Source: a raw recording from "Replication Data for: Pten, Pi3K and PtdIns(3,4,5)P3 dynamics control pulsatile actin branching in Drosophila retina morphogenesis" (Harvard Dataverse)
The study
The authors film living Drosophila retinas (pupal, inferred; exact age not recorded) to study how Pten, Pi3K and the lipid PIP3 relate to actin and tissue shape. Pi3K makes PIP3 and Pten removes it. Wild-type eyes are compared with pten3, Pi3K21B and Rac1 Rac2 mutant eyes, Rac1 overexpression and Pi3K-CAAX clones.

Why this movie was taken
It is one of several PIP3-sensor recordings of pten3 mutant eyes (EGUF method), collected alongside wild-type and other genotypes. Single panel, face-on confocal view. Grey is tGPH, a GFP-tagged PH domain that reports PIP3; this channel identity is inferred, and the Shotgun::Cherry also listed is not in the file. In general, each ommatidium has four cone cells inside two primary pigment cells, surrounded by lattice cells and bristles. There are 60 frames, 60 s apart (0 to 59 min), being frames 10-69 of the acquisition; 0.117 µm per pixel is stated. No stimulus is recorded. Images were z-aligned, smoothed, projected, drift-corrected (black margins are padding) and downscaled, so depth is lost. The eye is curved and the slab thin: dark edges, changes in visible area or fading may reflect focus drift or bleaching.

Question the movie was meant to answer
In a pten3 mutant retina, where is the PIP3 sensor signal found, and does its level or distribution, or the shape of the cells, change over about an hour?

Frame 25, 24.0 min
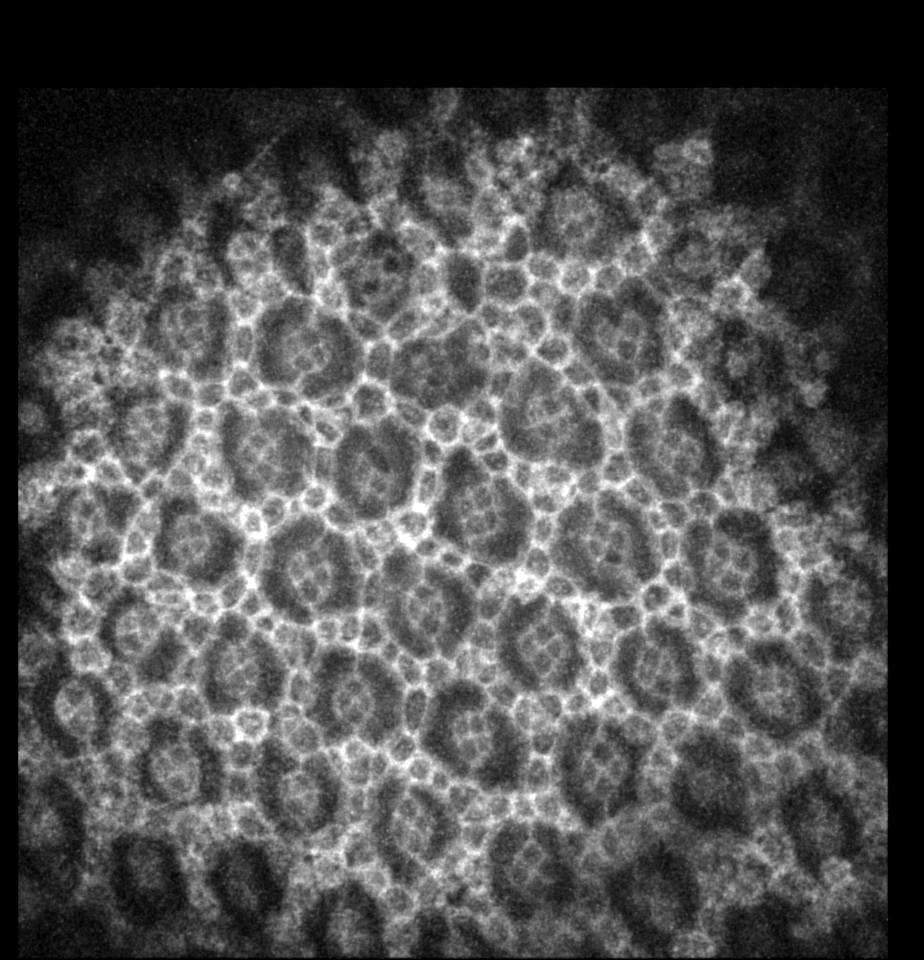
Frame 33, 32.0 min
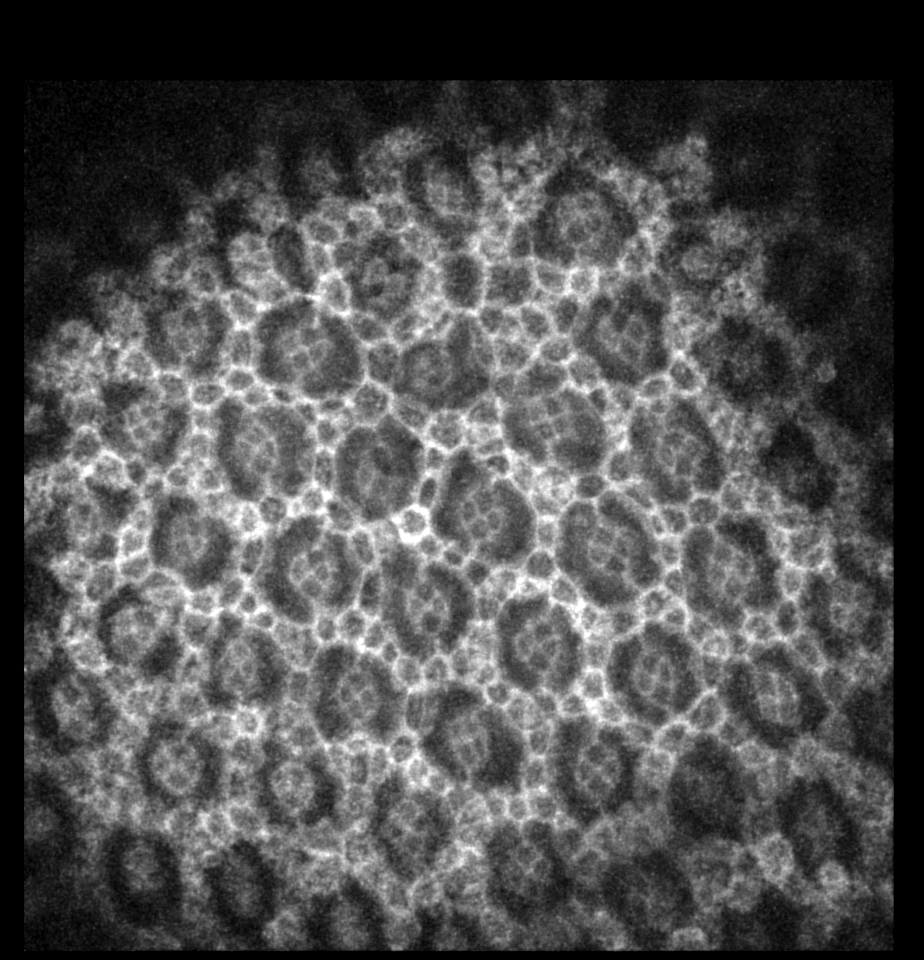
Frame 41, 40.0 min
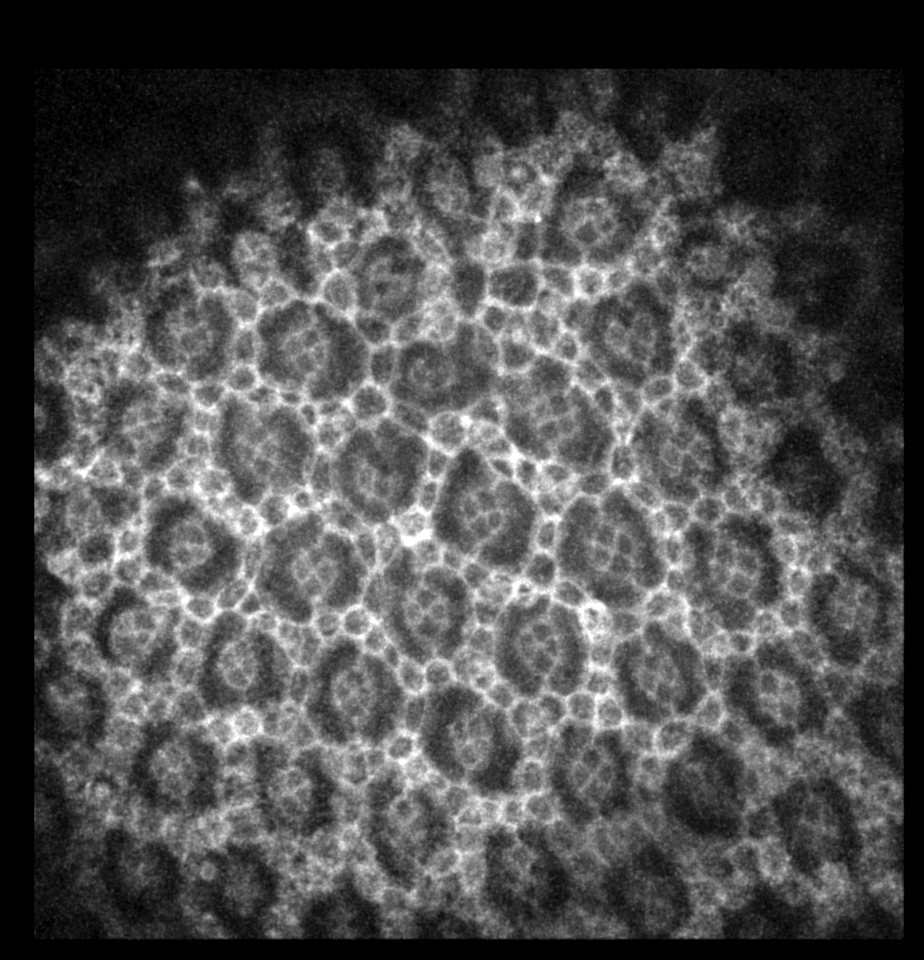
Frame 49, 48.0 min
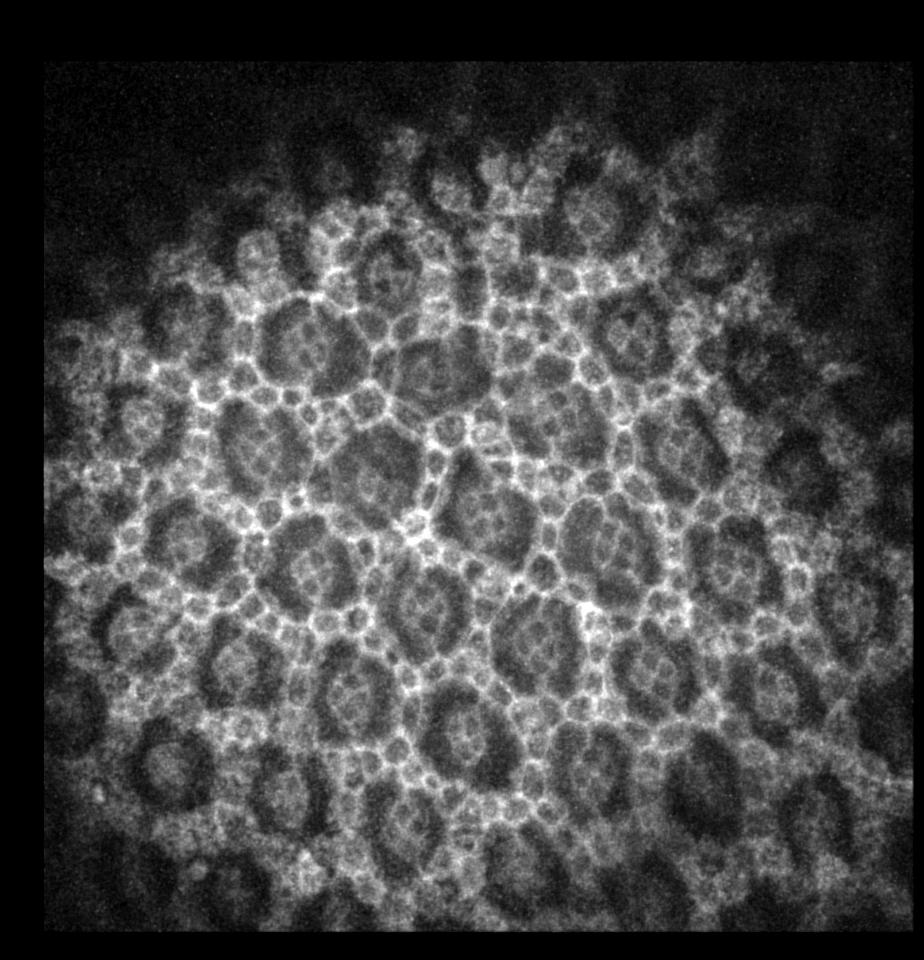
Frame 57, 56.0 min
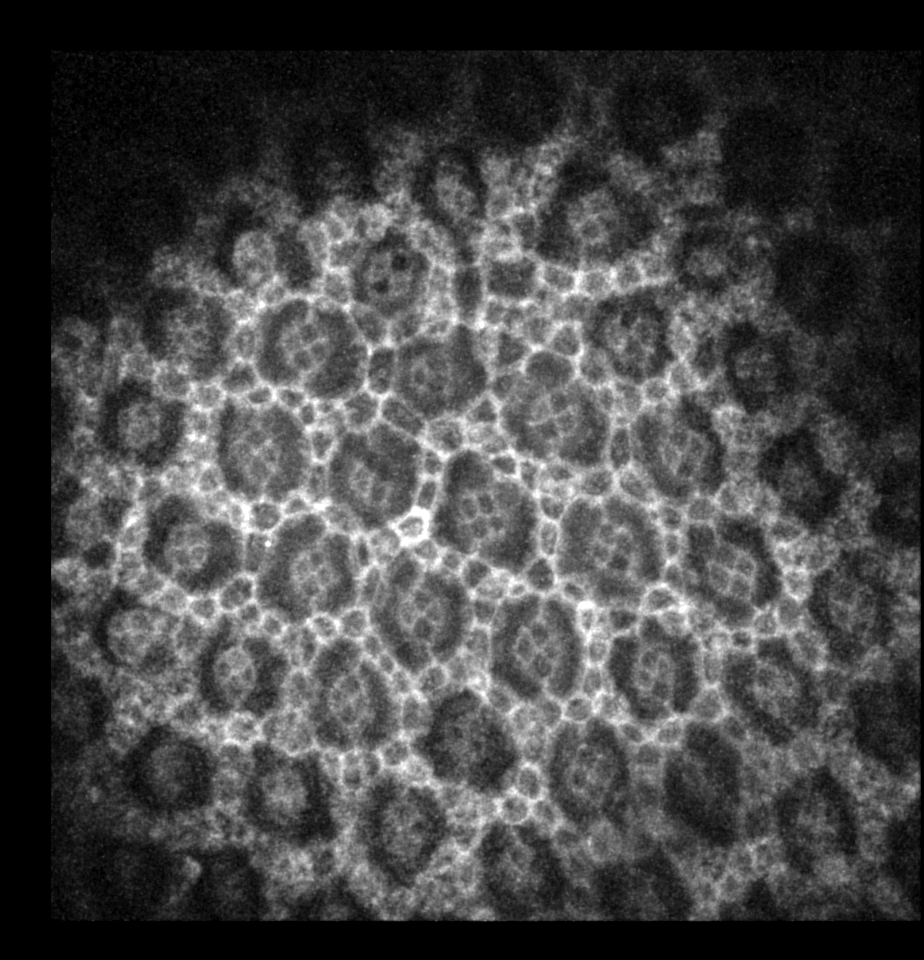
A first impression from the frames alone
TGPH moves between the middle of the cell and its rim partly independently of cell area. The frames show this cell narrowing and filling with tGPH around 27 to 30 min. It then becomes a bright ring by 31 to 33 min although, by the earlier measurements, its area had hardly recovered. It fills again from about 44 min, is a star-like spot at 47 to 50 min, and reopens as a bright-rimmed polygon by 55 to 57 min. In other epithelia, medioapical and junctional actomyosin can alternate during pulses. I infer that a PIP3-sensor pool may alternate in the same way, with its return to the rim preceding relaxation. Crowding of membrane by area loss alone predicts that signal tracks area, which it does not do at 31 to 33 min. Membrane folds entering the section remain possible.

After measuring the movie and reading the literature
One cell's centre dims without changing size
In one bright-edged cell of a fly eye lacking Pten, the PIP3-sensor signal in the middle of the cell fell by about 12-14% twice without a change in cell size, but the edge did not measurably brighten in exchange and only one of the two falls was followed by the cell expanding.

Tests that cannot be run here come first: no raw z-stack, no neutral membrane marker, no unclipped target rim and no myosin channel. Those that could be run came out against the proposed exchange.

Seen: the cell is a rounded, strongly outlined cell where several ommatidia meet. Its outline was traced in 60 of 60 frames. Its centre brightened as it narrowed, then dimmed twice at flat area. In the first event the area is 690 and 693 px, while the interior falls from 177 to 155 grey levels. The surroundings and field sharpness barely change. The ring is present in every frame and does not brighten in the first event (238 both sides), though nearly half its pixels are at the display ceiling. With area regressed out, the step is within this cell's own fluctuations (p=0.15).

The interpretation needs two things: a rim gain when the centre dims, and expansion afterwards. In three pten3 movies there are 27 independent flat-area falls, in 4 of 27, 7 of 22 and 11 of 47 cells. The rim rose in 5 of 27 and the area later grew in 14 of 27, which is chance. Re-segmenting the main movie gives 2 of 6 and 4 of 6. In the target, one of two falls was followed by expansion and the other by 12-14% shrinkage. In movie 4 and the re-segmented main movie few rim pixels are saturated in these events (3% and 5%), so clipping does not hide a gain there. Central and rim signals vary together in most cells, though shared blur favours that.

Against my reading: crowding by area loss cannot explain the flat-area falls, the first fall was followed by a 6-9% expansion, the target's rim and centre are nearly uncorrelated frame to frame, and wild type gave only one such fall in 18 cells. The last cannot be compared fairly, because display scaling differs.

Untested: cause. Projection of a thin slab through a curved eye, smoothing and clipping could have produced all of it: a fold or small depth change of one cell would dim its centre without changing its outline. A lag under one minute could not be seen. The cell has the brightest rim of 134 tracked regions, so 'lattice cell' is uncertain.

The source paper could not be read, only the record. The nearest opened paper, PMC7132776, shows junctional/apicomedial actin cycling in abdominal cells with raised Rho1. Nothing new is established beyond a modest central fluctuation in one cell and similar falls elsewhere.

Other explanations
1. Exchange of a PIP3 pool between middle and rim, return to the rim preceding relaxation (the reader's idea): about 5%. Tests came out against it. Rim gain during flat-area falls: 5 of 27 falls in three pten3 movies, mean rim change -2.7, -1.3, -1.9% against base about 0; 2 of 6 on re-segmentation. Later expansion: 3 of 6, 5 of 8, 6 of 13 (14 of 27, chance; base fraction 0.47-0.53); 4 of 6 on re-segmentation, mean 0.0%. In the target 1 of 2: +6 to +9% after event 1, -12 to -14% after event 2. For it: event 1 only, plus one wild-type event followed by +21%.
2. Crowding or optical spill from the rim. Contributes to the fills (model-data r about 0.5), not to the flat-area falls. As sole cause about 10%.
3. Depth change or fold in this one cell (inside the best explanation). Steady field sharpness does not exclude it. In wild type, central Shg::Cherry does not track central tGPH (r 0.07+/-0.04, 36 cells), but E-cadherin is not a neutral membrane marker.
4. Not an ordinary lattice cell: brightest rim of 134 tracked regions (237 vs median 183), at a meeting point of ommatidia; a bristle-group cell is possible. Inferred, about 35%, compatible with the others.
5. Movie-wide fading, drift or focus as cause of event 1: under 5%.

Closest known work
PMC7132776 (opened, passages), nearest: in Drosophila abdominal larval epithelial cells, raised Rho1 makes cells cycle between a junctional cortical and an apicomedial actin network. Same: middle/rim alternation in a fly epithelium. Different: actin, not PIP3; other tissue and genotype; there the alternation was shown, here it was not.
PMC4445457 (opened, passages): ventral furrow myosin pulses include a class with no measurable constriction; Rok can pulse medioapically or junctionally. Same: central pulses uncoupled from area. Different: myosin/Rok, embryo, about 85 s period, poorly sampled at 60 s.
PMC11001887 (abstract only): basal actomyosin pulses with Rac1 and Rho1 in follicle cells.
Left as new: nothing established; a PIP3-sensor version of this alternation was not found in the openly searchable literature, nor demonstrated here.

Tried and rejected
Correction: main and movie 1 results in checks come from the first segmentation (11-column files, minima with height threshold and solidity filter); movie 4 and wild type come from the second (10 columns), as a check showed. Columns used for area, interior and rim are the same. Column 7 in the first version is eccentricity, so the 'rim sat' of 0.666 and 0.780 printed in a check for main and movie 1 is not saturation and is discarded. Saturation for movie 4 events is 0.028 and for re-segmented main events 0.047, so clipping does not explain the missing rim gain there. Main was re-segmented with the second method on a central crop (47 cells) and agrees; movie 1 was not. Tracks in a check run 40-64 frames without gaps. The target is absent from these population counts in the first segmentation (track frames 19-54, 36 frames); the step criterion does find its steps on the separate trace. Selection by area and contrast may include cone cells. Wild-type movie 6 segmentation did not finish. Rac1 Rac2 and Pi3K-CAAX movies were not opened.

